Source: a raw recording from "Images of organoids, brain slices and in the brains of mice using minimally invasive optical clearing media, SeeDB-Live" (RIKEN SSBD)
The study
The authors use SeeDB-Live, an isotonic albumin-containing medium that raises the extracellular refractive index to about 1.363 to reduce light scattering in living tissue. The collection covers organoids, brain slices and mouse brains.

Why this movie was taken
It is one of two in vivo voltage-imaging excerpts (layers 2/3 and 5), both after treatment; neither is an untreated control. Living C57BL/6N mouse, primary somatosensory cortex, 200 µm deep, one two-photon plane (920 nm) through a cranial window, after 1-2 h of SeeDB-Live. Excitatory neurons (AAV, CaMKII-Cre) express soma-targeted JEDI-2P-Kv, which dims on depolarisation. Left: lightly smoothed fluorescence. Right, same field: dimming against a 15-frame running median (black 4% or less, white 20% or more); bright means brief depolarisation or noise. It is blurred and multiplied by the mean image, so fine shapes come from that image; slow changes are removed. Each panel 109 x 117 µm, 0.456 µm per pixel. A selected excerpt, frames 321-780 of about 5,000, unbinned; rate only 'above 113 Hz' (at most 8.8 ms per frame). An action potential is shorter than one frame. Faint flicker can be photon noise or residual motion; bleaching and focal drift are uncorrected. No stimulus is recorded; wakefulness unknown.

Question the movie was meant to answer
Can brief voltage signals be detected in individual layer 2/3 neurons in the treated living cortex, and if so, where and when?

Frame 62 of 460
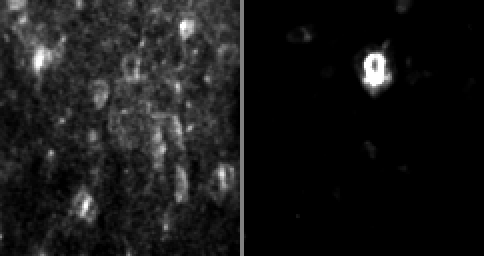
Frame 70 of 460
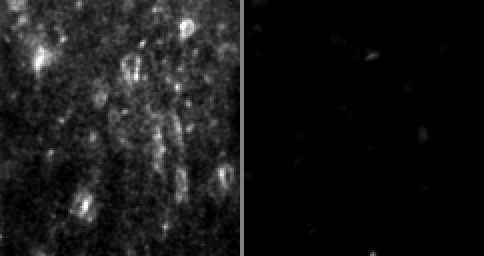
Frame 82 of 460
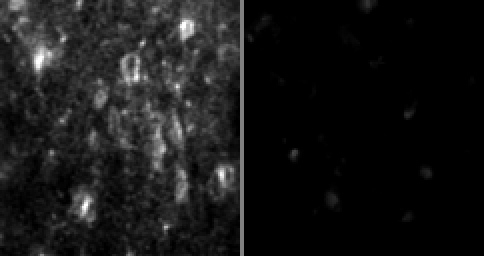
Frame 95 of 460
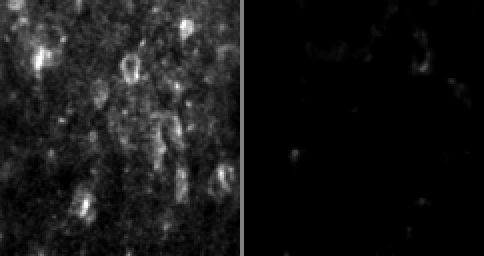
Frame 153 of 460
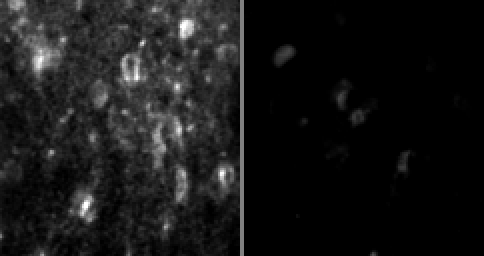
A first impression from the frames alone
Two neurons fire in loosely linked pairs, and scan-corrected timing may put the ringed neuron first in the tightest pairs. Seen: strong soma-wide dips pair at 62/63, 69/69 and 443/444, with 161/164 looser and in reverse order. The narrow neuron also fires alone at 80, 332 and 454. Inference: if the raster runs from the ringed toward the narrow neuron, the narrow one is sampled several milliseconds later in each frame. All three tight pairs would then be ringed-first, by roughly 4 to 13 ms, including frame 69, where the ringed neuron dims mainly at its base. That refines the notes' view that either cell can lead. Shared intermittent excitation remains the leading guess, and the reversed 161/164 pair argues against simple one-way drive. Events are few, narrow-neuron events are clustered, and the excerpt was selected.

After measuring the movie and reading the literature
Two cortical neurons sometimes fire nearly together
In a four-second clip of living mouse cortex, two neurons about 57 micrometres apart fired close together more often than chance shifts would give (3 of 8 spikes of one cell), but too few pairs and an unknown scan direction leave open which cell, if either, fires first.

First what could not be tested: scan direction, line time and the other roughly 4,500 frames are not in this file, so firing order and the true coincidence rate cannot be settled, and there is no second spiking pair to repeat the test.

Two neurons in this field fire. The ringed soma dims 16-27% in eight frames and the narrow soma 19-32% in seven; none of nine other soma-like regions does, although injected 20% dips were recovered 50 of 50 times. The signal is measured in the fluorescence panel, so the blurred, mean-weighted right panel did not create it. Running-median subtraction hides slow shared changes, and choosing an active excerpt could inflate coincidences.

Pairs are as described: 62/63, 69/69, 443/444, and looser, reversed 161/164. Within one frame, 3 of 8 ringed events have a partner against 0.33 expected under circular shifts (p=0.004; about 0.007 over six windows), and p stays at or below 0.03 with any one tight pair removed. Against a frame-precise reading, same-frame coincidence is not significant (1 of 8) and five-frame jitter gives p=0.07. Four strong ringed-only events were missing from the first list.

The new claim, ringed-first in all three tight pairs after scan correction, is not supported. Being sampled later does not make a cell fire later. At 69 the ringed cell is dim only in its lower rows, as if its spike began during a downward scan; the narrow cell, already dim throughout, could then have fired from 5.1 ms before to 3.7 ms after it, and the fit gives 10% for ringed-first. Against my reading, a left-to-right raster fits almost as well and puts all three best estimates ringed-first, though 69 spans -3.7 to +4.0 ms. For 62/63 and 443/444 ringed-first holds by bounds only if the scan runs down; upward bounds include zero. Pair 161/164 is narrow-first in every case fitted. Over four pairs: two ringed-first at best, one undetermined, one reversed.

Shared intermittent excitation is the best guess (58%), but its cause is untested. The rest of the field dims slightly at 443/444 (1.2-1.6%) and not at 62/63 or 69: weak support for common input or a small brightness fluctuation, too small to make the somatic dips. Quiet-period correlation is near zero (0.076), against strong shared drive. Chance in a selected excerpt is 28%, one-way drive 8%.

Nearest opened paper: PMC4933716, short-delay co-firing in rat vibrissal cortex. What is left as new is one optically identified pair. The source passages read report spike detection, not pairing; Extended Data Fig. 8f,g was unavailable.

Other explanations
(1) Chance in a hand-chosen excerpt, about 28%. For: 8 and 7 strong events, clustered; window chosen after looking; excerpt selected. Against: p about 0.007 over windows; p<=0.03 with any tight pair removed. Only two cells fired repeatedly, so there was no choice among many pairs.
(2) Direct or oligosynaptic drive from ringed to narrow, about 8%. For: 62/63 and 443/444 ringed-first in most fits (downward: 8.8 and 11.8 ms). Against: 161/164 reversed by 14-39 ms under either row direction; 4 of 8 ringed events have no narrow partner within 3 frames; reliable recruitment of neighbours by one pyramidal cell is under 1% (PMC5911487).
(3) Illumination, detector or motion artefact, about 4%. For: at 443/444 the field dims 1.2-1.6%. Against: that is far below the cells' 22% and 32%; displacement is at most 0.05 px; no common dip at 62, 63, 69.
(4) One cell seen twice, under 2%. Against: each has full-size solitary events.

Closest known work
PMC4933716 (opened, passages), the nearest: electrode array in vibrissal cortex of urethane-anaesthetised rats; nearby sites correlate more strongly at short delays, with an example peak at 7 ms. Same: spontaneous loosely timed co-firing in somatosensory cortex. Differs: rat, electrodes, large event counts. Left as new: only one optically identified L2/3 pair with 3 tight coincidences.
PMC5911487 (opened, passages): driving one L2/3 pyramidal cell reliably recruits <1% of neighbours in mouse V1 (it cites 2.1% from Kwan and Dan). Same: L2/3 neighbours in vivo. Differs: causal stimulation, calcium imaging, V1.
PMC13076227 (source, opened): spike synchrony within +/-7 ms among olfactory bulb ROIs. Differs: tissue and modality.
PMC13082015 (opened, passages): synchronised subthreshold dynamics across neurons under two-photon voltage imaging; other indicator, visual stimulation.
PMC6509281 (not opened; abstract): up and down states under anaesthesia in barrel cortex.

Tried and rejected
Scan direction from within-soma dimming: among row scans downward fits better by about 25 chi-square, but about 13 of that comes from weak event 253, which spans two frames; columns left-to-right fit within 0.6-6 and right-to-left within 10-14. Layer 5 steps point both ways (175 lower rows; 297 and 410 upper rows). Direction unresolved. The kernel model assumes one amplitude and shape per cell, so its intervals are optimistic, and a check put some ringed onsets (such as 287) more than a frame before the dip.
Subthreshold link (event-triggered averages, quiet correlation): nothing seen, low power. Further participating cells: none among nine ROIs; at 69 regions C, D and H dip 1.9-2.7 SD, not significant alone. Field-wide dimming at the five pair frames averages -1.3 SD, permutation p=0.005, against -0.2 SD at solitary events, but it is carried by 443/444 and was tested after seeing it.

